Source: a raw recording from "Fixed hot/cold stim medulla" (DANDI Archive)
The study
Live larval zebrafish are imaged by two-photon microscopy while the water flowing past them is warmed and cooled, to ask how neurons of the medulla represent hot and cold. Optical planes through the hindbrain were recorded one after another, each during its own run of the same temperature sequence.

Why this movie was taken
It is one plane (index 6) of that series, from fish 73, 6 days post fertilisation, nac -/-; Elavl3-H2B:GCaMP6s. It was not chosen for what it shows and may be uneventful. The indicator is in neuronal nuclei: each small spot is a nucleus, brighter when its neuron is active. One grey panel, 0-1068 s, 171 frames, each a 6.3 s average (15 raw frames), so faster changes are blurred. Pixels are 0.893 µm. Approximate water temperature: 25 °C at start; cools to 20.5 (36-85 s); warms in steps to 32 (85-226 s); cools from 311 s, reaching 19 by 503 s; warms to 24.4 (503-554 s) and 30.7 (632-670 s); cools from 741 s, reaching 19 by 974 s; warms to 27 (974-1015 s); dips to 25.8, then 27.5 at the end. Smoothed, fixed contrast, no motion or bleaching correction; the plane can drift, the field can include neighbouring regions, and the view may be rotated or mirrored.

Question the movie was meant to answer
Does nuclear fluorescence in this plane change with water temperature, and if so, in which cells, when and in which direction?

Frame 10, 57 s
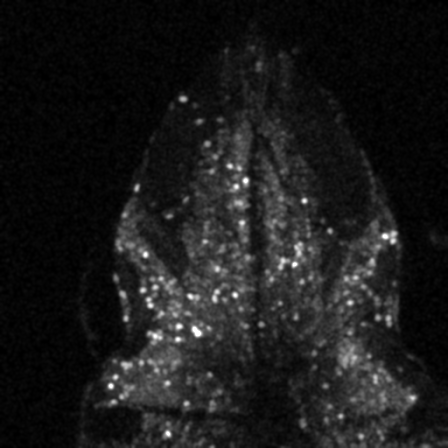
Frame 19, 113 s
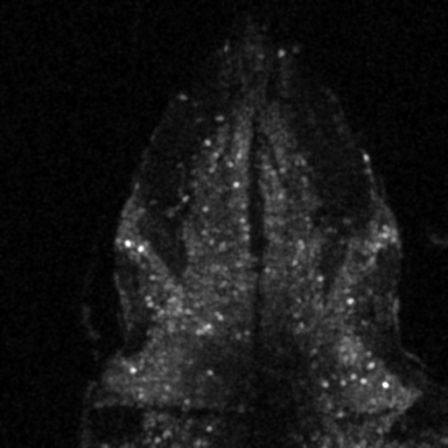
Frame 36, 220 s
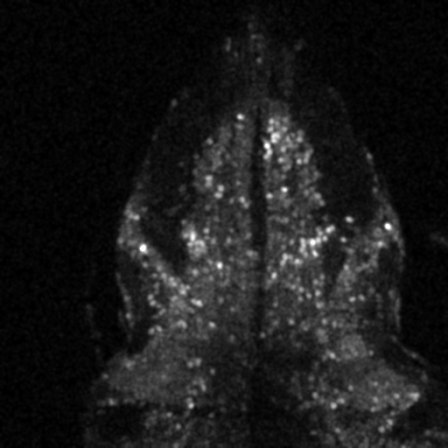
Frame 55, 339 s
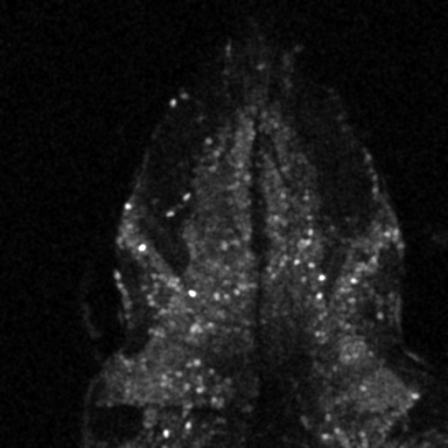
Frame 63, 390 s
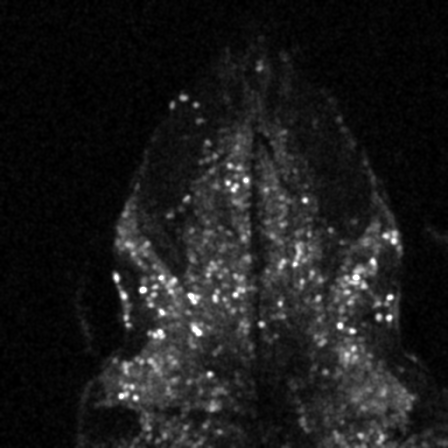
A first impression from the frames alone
A candidate cooling-rate neuron that follows fast falls across a wide temperature range and goes silent in slow drift. Seen: a nucleus at one fixed place is bright at 57 s, absent at 302 s, and lit at 333-364 s, when the water is still well above 26 °C. It stays on to about 408-427 s and is gone by 484 s. In the third cooling it is lit at 785-823 s during the fast fall, missing at 854-861 s during the slow drift near 25 °C, back at 880-911 s when fast cooling resumes, and gone by 942-974 s when it slows again. An elongated neighbour stays visible at 854-861 s, so a loss of focus alone is a poor explanation. Most cold-recruited cells here seem to need cool water as well as a fall; this one mainly follows the fall. Inference: it may carry the rate of cooling, an input from which the level-and-rate population could be built. Weak points: it is not clearly lit at 760 s, early in the third fall, and its 785 s onset coincides with a broad burst.

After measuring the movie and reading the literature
One fish hindbrain neuron follows falling temperature, not coldness
In one young zebrafish, a hindbrain nerve cell switched on in all four fast coolings and was off or weak when the water cooled slowly or stayed cold; about twenty other cells in that fish passed the same test, and none did in two other fish.

What this movie cannot test comes first: whether the cell grades with rate, whether swimming drives it, and what it connects to. A test that could be run went against a general claim: two other fish showed no such cells (0 of 1231), although planted rate-like signals were found in at least 76% of trials there.

What is seen is a real nucleus at one fixed place. It lights in four of four fast falls, beginning at 24.8, 31.4, 31 and 24.5 C. In the second it is on by about 29 C and dark by 452 s, though the water is still cold. Near 25 C it is saturated in a fast fall, weak in a slow one, and dark when the water is held or warming. Smoothed cooling rate explains 80% of its signal, coldness 11%, a temperature band 12%; bursts make no difference and each half of the movie predicts the other.

Several measurements disagree. It returns for one frame at 848 s in the slow drift, after a burst. It rises before the first recorded fall, where the model predicts nothing, and fires once at steady 31 C. Its onset at 867 s is also slightly early. The elongated neighbour proved to be two nuclei that lean the same way. The missing answer to the last short dip does not count against rate, because the preceding warming cancels it in the 25 s average.

Could the processing have made this? The 1.3-pixel smoothing mixes neighbours, but fitting the nuclei separately leaves the result intact. Averaging 6.3 s blurs fast events and could hide swim-locked firing; it cannot create gaps of tens of seconds. Fixed contrast clips the bright phases, so grading with rate is lost. It is a single plane, not a projection; drift is a few pixels and corrected, and neighbours stay lit when this cell goes out.

So the cell carries recent cooling. Whether it computes a rate or adapts over about 25 s cannot be told: the two are identical here (correlation 1.00). In the same fish 10, 4, 5 and 2 nuclei in four planes pass the test, about 1%; the plane with 2 is at chance, stricter limits leave 5, 2, 2 and 0, and the windows were tuned on this movie.

Cooling cells that adapt are known in mouse spinal cord (PMC8374708) and rate-tracking cells in flies (PMC10624821). What may be new is only the place: one larval zebrafish hindbrain. The record reports no results, and the laboratory's paper was not available.

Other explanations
1. Adapting cool cell with a threshold: not separable from rate; about 40%, and included in 'recent cooling'. 2. Neuron tied to cooling-driven swimming or arousal: swimming not recorded. For: activity at about 283, 786 and 848 s near bursts, and the rise before 36 s. Against: excluding burst frames changes nothing, and it stays steadily on for about 110 s. About 15%. 3. Cold level or band: R2 0.11-0.12, off at 19-20 C. About 3%. 4. Drift or focus: in-plane shift range 4.6 px, corrected; neighbour (297,216) rises 0.58 to 0.97 at 855-867 s while the target is 0.10-0.33; a nucleus 6 px away stays lit at 446-490 s. About 3%. 5. Two nuclei mistaken for one: same peak pixel; unmixed trace still 0.76 against 0.09. About 3%. 6. Water-time error: times are approximate; an offset could explain the rise before 36 s but not the later delays of about 22 and 38 s.

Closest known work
Nearest, PMC8374708 (opened): mouse spinal lamina I projection neurons prefer innocuous cooling and adapt to maintained cold. Same: cooling-selective, adapting. Differs: size follows end temperature and not rate over 0.2-2 C/s; mouse spinal cord. PMC10624821 (opened): fly TPN-III and lateral horn neurons track rate independent of absolute temperature. Same: rate across a wide range. Differs: respond to warming too; faster changes; insect. PMC4851551 (opened): fly larval cool cells respond to falls of millidegrees per second; primary receptors. PMC4843090 (opened): no matching passage. Left as new: a few such cells in one larval zebrafish hindbrain, as far as open papers show.

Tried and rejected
Cold level, band, level plus rate (adds 0.01 to R2), focus loss, neighbour bleed, burst locking. Withdrawn from my first draft: a stated rate threshold (four ramps cannot set one), the last dip as evidence against rate (wrong), and gentler ramps as an excuse for the other fish (detection power there was 76-97%). The first window test missed the target; windows were then changed, so a check counts were made knowing the target. The rate shape of a check was fitted to the target, so its rank of first is circular. The looser a check test gave 28 regions here, 19, 15, 13, then 4 (null maximum 5) and 0. The free 'level' fit of a check (R2 0.44) used a 917 s lag and negative gain. Power used idealised traces and shuffled noise, so it is optimistic.

